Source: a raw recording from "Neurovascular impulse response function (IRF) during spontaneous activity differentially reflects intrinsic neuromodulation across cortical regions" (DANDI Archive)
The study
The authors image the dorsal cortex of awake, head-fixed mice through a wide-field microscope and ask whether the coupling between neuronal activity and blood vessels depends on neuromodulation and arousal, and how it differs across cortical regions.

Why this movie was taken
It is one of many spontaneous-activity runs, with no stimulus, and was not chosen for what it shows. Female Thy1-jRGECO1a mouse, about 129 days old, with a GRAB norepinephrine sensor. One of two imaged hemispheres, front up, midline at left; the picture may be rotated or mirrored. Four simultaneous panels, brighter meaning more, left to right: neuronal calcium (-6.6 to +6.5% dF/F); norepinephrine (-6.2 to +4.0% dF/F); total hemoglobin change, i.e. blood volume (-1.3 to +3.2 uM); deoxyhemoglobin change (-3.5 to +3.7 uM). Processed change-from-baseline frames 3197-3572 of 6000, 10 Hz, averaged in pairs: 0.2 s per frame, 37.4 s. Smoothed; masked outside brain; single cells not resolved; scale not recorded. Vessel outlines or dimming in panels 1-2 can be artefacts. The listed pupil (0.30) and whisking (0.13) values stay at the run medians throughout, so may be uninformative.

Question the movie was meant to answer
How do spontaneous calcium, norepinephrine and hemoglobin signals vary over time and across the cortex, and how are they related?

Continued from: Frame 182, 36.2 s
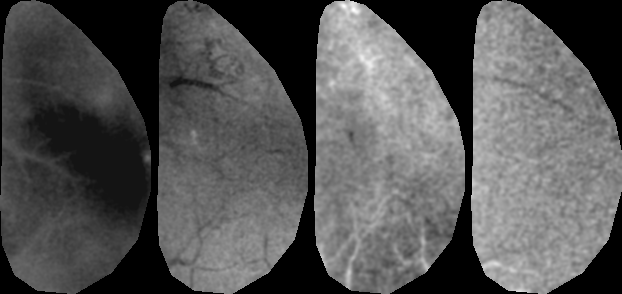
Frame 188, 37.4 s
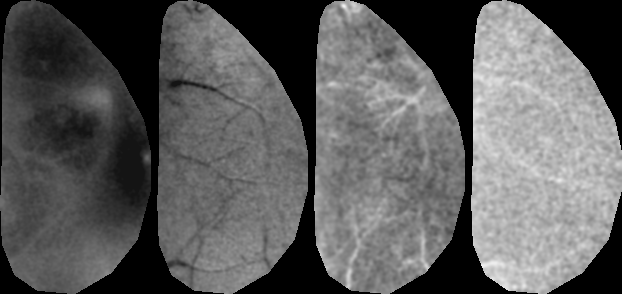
The deep silence breaks up into moving local foci while the hemisphere slips back into oxygen deficit. Lateral neurons recover only partly by 36.6–36.8 s, still about 4% below baseline, as posterolateral cortex brightens, and central neurons stay quiet. A new silent focus appears centrally-laterally at 37.0 s and shifts to the lateral margin by 37.2–37.4 s, where it deepens. Frontal neurons also fall quiet, to their lowest calcium of the recording, leaving a small anterolateral patch relatively active from 36.8 s. This looks like successive local down states within a generally quiet hemisphere rather than one lasting shutdown, though calcium alone cannot prove it.

Diffuse frontal and lateral blood volume drains by 37.4 s, a plausible one-second-delayed effect of the 36.2 s silence. The forked anterolateral branches stand out from 37.0 s, probably too soon to be driven by the adjacent firing alone.

Deoxyhemoglobin rises everywhere and the frontal vein changes from oxygen-rich to dark-blooded, so oxygenated hemoglobin is falling as inflow wanes. Norepinephrine brightens anteriorly as volume drops, while vein shadows sharpen, so hemoglobin crosstalk still prevents a firm reading of adrenergic tone.

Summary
Active cortical neurons relax nearby arterioles; the added blood washes out deoxyhemoglobin and drains into veins. Norepinephrine can add constriction. The movie opens with medial cortex active and engorged and deoxyhemoglobin low (0.0 s). Medial firing collapsed within about a second, norepinephrine peaked across the hemisphere at 1.8–2.0 s as blood volume bottomed, and the hemisphere was deoxygenated by 2.4–3.0 s. Another run of this mouse shows the same sequence beginning with a wider pupil and more whisking, so this is probably the tail of an arousal or movement bout. Thereafter neurons fired in brief regional bursts separated by moving silence, mainly in lateral, anterolateral, central and frontal cortex. Blood often followed at the same place after about one second (7.6, 12.8, 18.0, 20.2 and 31.0–33.2 s). An anterolateral arterial tree narrowed at 1.4, 4.4, 8.0, 11.4, 14.2 and 17.4 s, then less regularly at 22.8, 28.7 and 35.6 s; posterior branches constricted early and were dilated from 24.0 s. Deoxyhemoglobin swung almost uniformly, with veins alternately oxygen-rich and dark-blooded. Calcium and norepinephrine also drifted down by about 3% over the clip, from falling arousal or a drifting baseline. Deep silence covered central and lateral cortex at 36.2 s and broke into local foci by 37.4 s.

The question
The movie answers partly. Calcium varies fastest and most regionally: one hemisphere-wide course accounts for about half of its variation, against nearly 90% for deoxyhemoglobin and norepinephrine, with blood volume between. Frontal and lateral volume follows local calcium best at 1.0–1.2 s (correlation about 0.67), supporting neurovascular coupling; central and anterolateral coupling is weaker (about 0.33). Little volume follows the 21.0 and 27.8 s bursts, and posterior arteries relaxed without comparable firing, so local calcium is not sufficient. Norepinephrine runs opposite to volume with almost no lag, here and in three other runs, and vessel outlines follow hemoglobin almost exactly, so absorption is certainly present. Yet the pulses at 1.8–2.0 and 14.4 s are two or more times larger than the vessels' own absorption predicts and include medial cortex, so some release is likely. The first preceded arterial narrowing at 4.4 s; at 14.4 s constriction had already begun. Its causal role is unresolved: the sensor's residual absorption error in tissue is unknown, and this is one run.

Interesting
First, the anterolateral tree constricted every 3.0–3.6 s for the first 17 s, and from 11.4 s its neurons often fired while it was narrow (11.4, 13.8, 17.2, 28.8 s). It may have its own vasomotor rhythm, with dilation following each burst; in other work strong pyramidal firing can itself constrict arterioles (PMC12017770), but here narrowing usually began first. I am confident of the volume changes, less of the cause. Two-photon diameter imaging while silencing local neurons would separate these.

Second, deoxyhemoglobin rose across the hemisphere even over quiet cortex, about half a second after blood volume fell and so sometimes while volume was recovering (2.4–3.0, 14.6–15.0 s). This could reflect slow venous clearance, altered global flow or systemic oxygenation, which breathing changes within seconds in awake mice (PMC6893036). I am confident of the pattern and unsure of its origin. Recording respiration, arterial oxygen saturation and flow by laser speckle would discriminate.

Third, coherent silence moved through cortex and gave way to firing (25.2–27.0, 36.2–37.4 s), and a central focus fell silent repeatedly (21.8, 23.4, 25.6, 29.6, 33.4 s). These may be local down states, perhaps during low arousal or drowsiness, since head-fixed mice often fall asleep (PMC7758068). Confidence is moderate for the movement and low for the mechanism. Simultaneous laminar recordings, pupil video and EMG would test it.

